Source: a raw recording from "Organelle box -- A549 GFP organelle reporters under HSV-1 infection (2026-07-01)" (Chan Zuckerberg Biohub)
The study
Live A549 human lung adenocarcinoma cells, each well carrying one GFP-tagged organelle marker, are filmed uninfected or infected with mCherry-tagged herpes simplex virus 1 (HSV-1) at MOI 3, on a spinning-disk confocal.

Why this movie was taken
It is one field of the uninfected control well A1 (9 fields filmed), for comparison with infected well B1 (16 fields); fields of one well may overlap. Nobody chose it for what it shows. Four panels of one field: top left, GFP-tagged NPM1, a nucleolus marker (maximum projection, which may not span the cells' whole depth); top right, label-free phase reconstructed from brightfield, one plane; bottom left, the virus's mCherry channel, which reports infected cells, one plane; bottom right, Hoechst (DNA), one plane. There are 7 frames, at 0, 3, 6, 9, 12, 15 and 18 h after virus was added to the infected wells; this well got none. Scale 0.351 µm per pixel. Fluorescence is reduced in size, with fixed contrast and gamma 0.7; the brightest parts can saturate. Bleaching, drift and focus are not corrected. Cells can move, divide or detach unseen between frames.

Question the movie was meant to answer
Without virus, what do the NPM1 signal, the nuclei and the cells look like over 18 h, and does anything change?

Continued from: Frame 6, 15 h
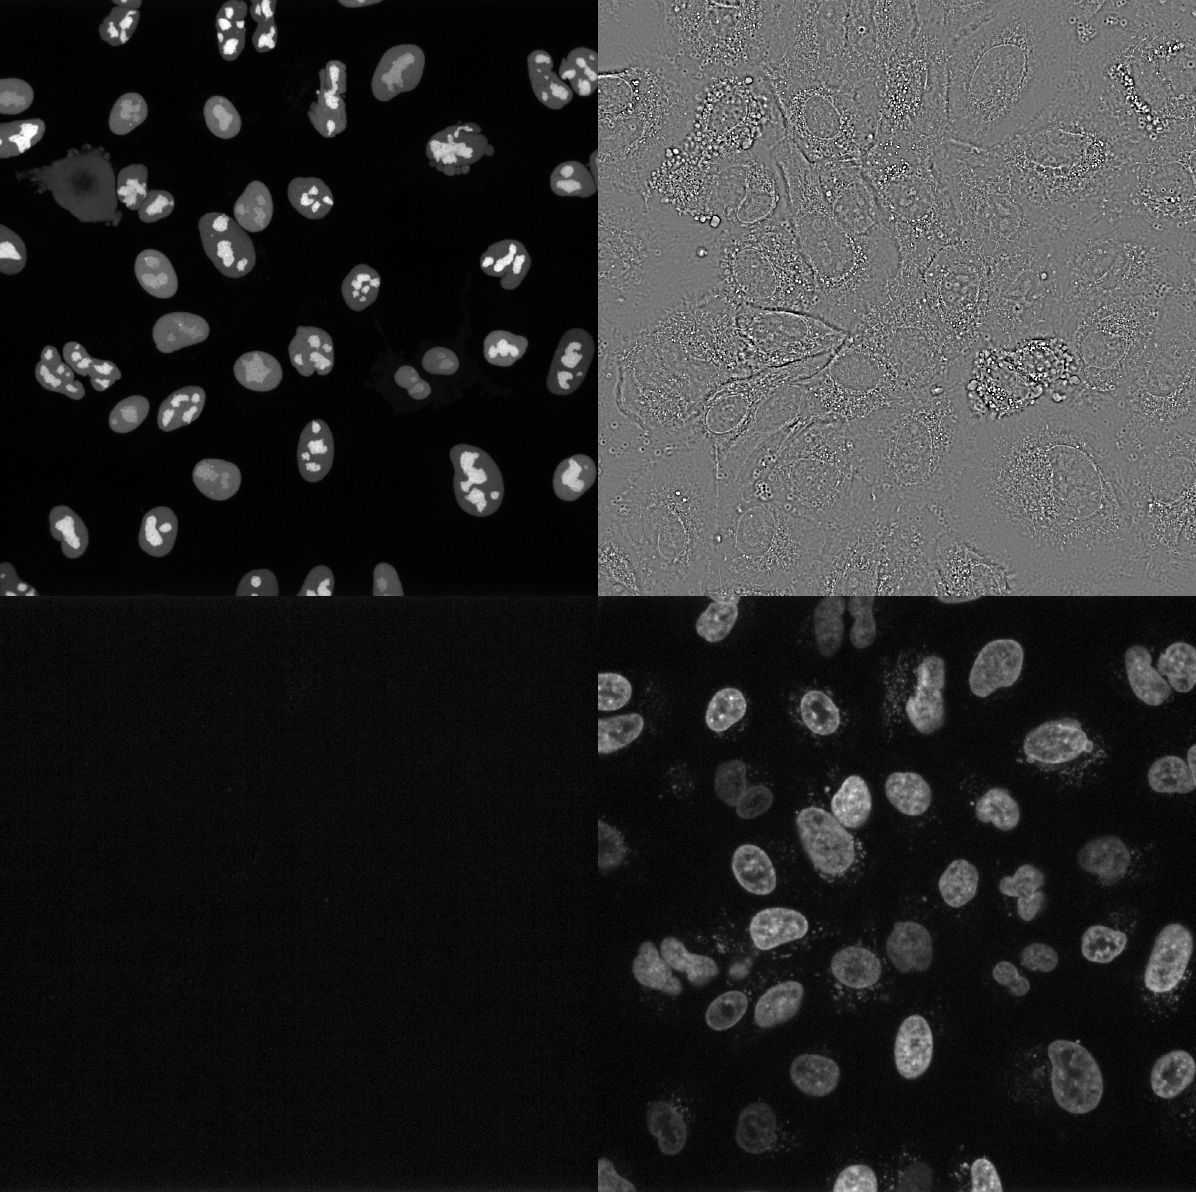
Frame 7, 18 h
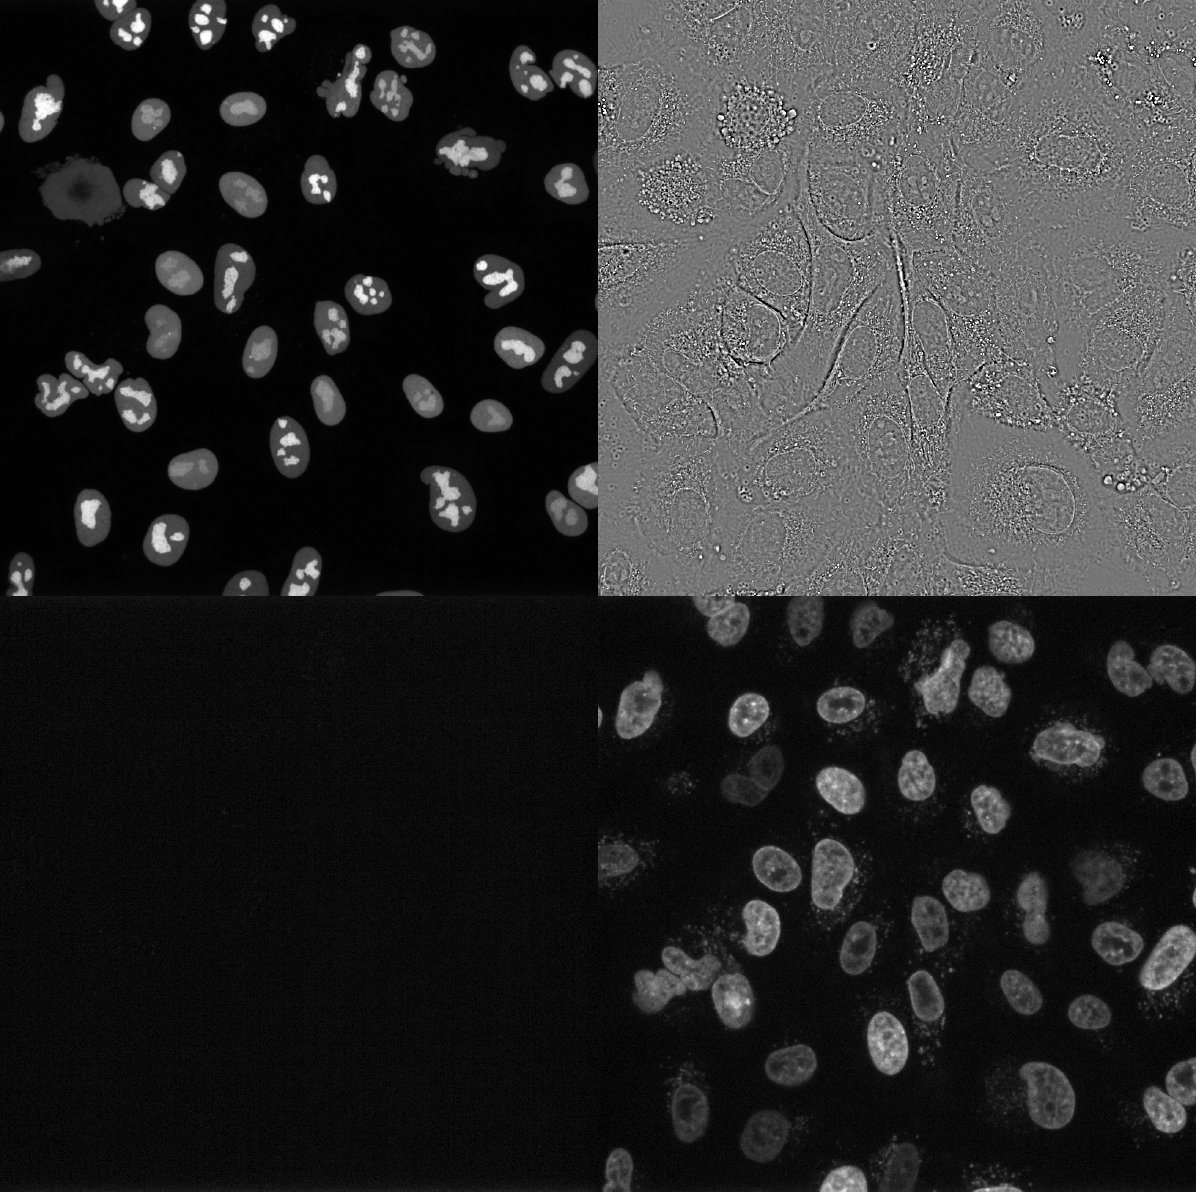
The cells keep cycling to the end, rebuilding nucleoli after each division. The right-of-centre sisters have lost their shared NPM1 haze, moved apart and re-formed nucleoli, still weakly contrasted. Both nuclei are now smooth ovals and roughly half again as large as at 15 h, so the bilobed one was probably a still-expanding early-G1 nucleus. Near the top, one large nucleus has been replaced by two smaller ones with several nucleoli and no haze, so a whole mitosis probably passed unseen within 3 h.

Other shape defects persist: the upper-right pair keeps its lobes and buds, the left-side pair is more folded, and the GFP-negative bilobed nucleus keeps its neck.

The probable anucleate cell still holds diffuse NPM1 and shows no Hoechst-stained nucleus. It has drawn in its margin slightly and gathered its granules centrally, so slow decline is now plausible too, although its NPM1 has not faded. mCherry stays dark; without virus, NPM1 disperses mainly around mitosis and usually returns, while misshapen nuclei can last throughout.

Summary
These uninfected A549 cells kept growing, migrating and dividing for 18 h. Islands with bare gaps at 0 h became a nearly continuous sheet by 15 to 18 h, as visible nuclei rose from roughly 25 to 47 through division, perhaps helped by migration. Interphase cells hold NPM1 in bright nucleoli over a dimmer nucleoplasmic pool. Mitosis is known to stop rRNA synthesis and dissolve nucleoli; the rounded cell at 9 h had spread its NPM1 evenly around condensed chromosomes. Probable telophase or early-G1 cells at 6, 9, 12 and 15 h showed the return: granular or weak nuclear NPM1 with a cytoplasmic haze that was gone by the next frame, leaving bright or, in the 15 h pair, weakly contrasted nucleoli. Two lobed cells with leaked NPM1 at 0 h had lost most haze by 3 h and all by 6 h, but their nuclei stayed misshapen. A probable anucleate cell kept diffuse NPM1 from 12 to 18 h. Intensely Hoechst-stained remains, probably of one dead cell, lay beside a central nucleus from 6 to 12 h.

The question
Without virus, most cells keep NPM1 in distinct nucleoli throughout, although nucleolar number, shape and brightness vary widely, and nucleolar contrast does not fall over 18 h. Three other fields of the same well also keep their nucleoli, whereas in one infected field most nuclei had lost nucleolar contrast by 12 h as mCherry rose; HSV-1 is known to redistribute NPM1 [PMC3019417]. The main change here is transient dispersal around probable mitoses, best shown at 6, 9, 12 and 15 h with recovery by the next frame in cells that rebuilt a nucleus. Most nuclei are smooth ovals, but lobed or budded ones are present from 0 to 18 h, and the cells become more crowded. mCherry stays essentially dark. The movie answers clearly for this field at a descriptive level. It answers only partly for lineages and mitotic errors, because 3 h gaps hide divisions, and one field cannot give baseline rates. Hoechst dimming cannot be separated from bleaching, dye loss or focus.

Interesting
1. The left-side cell beside two touching nuclei may be anucleate, with diffuse NPM1 lasting at least 6 h because it has no nucleus to import it. Its NPM1 is about as bright as in the mitotic cell at 9 h and does not fade. Confidence is moderate; slow death or a nucleus outside the Hoechst plane could mislead, though a nucleus with an intact envelope should have gathered NPM1 in the projection. Imaging every 5 minutes with histone and membrane markers, then Hoechst stacks and a death dye, would test this.

2. The upper-right lobed nuclei regained NPM1 and large nucleoli yet kept their buds, so import and nucleolar assembly may tolerate bad nuclear shape. Their bright NPM1 bodies grew from about 3 to 15 µm² on average between 0 and 6 h, as fewer, larger bodies formed. I am confident of the persistence, less of the mitotic cause. Lamin staining, an import reporter and nascent-RNA labelling would test envelope integrity, import and rRNA output; earlier filming would test origin.

3. Many cells have Hoechst puncta around the nucleus in most frames. These could be dye in lysosomes, mitochondrial nucleoids, cytosolic DNA or mycoplasma; the puncta are clear, their identity is not. LysoTracker, TFAM staining, DNase treatment of fixed, permeabilised cells and mycoplasma PCR would separate these.

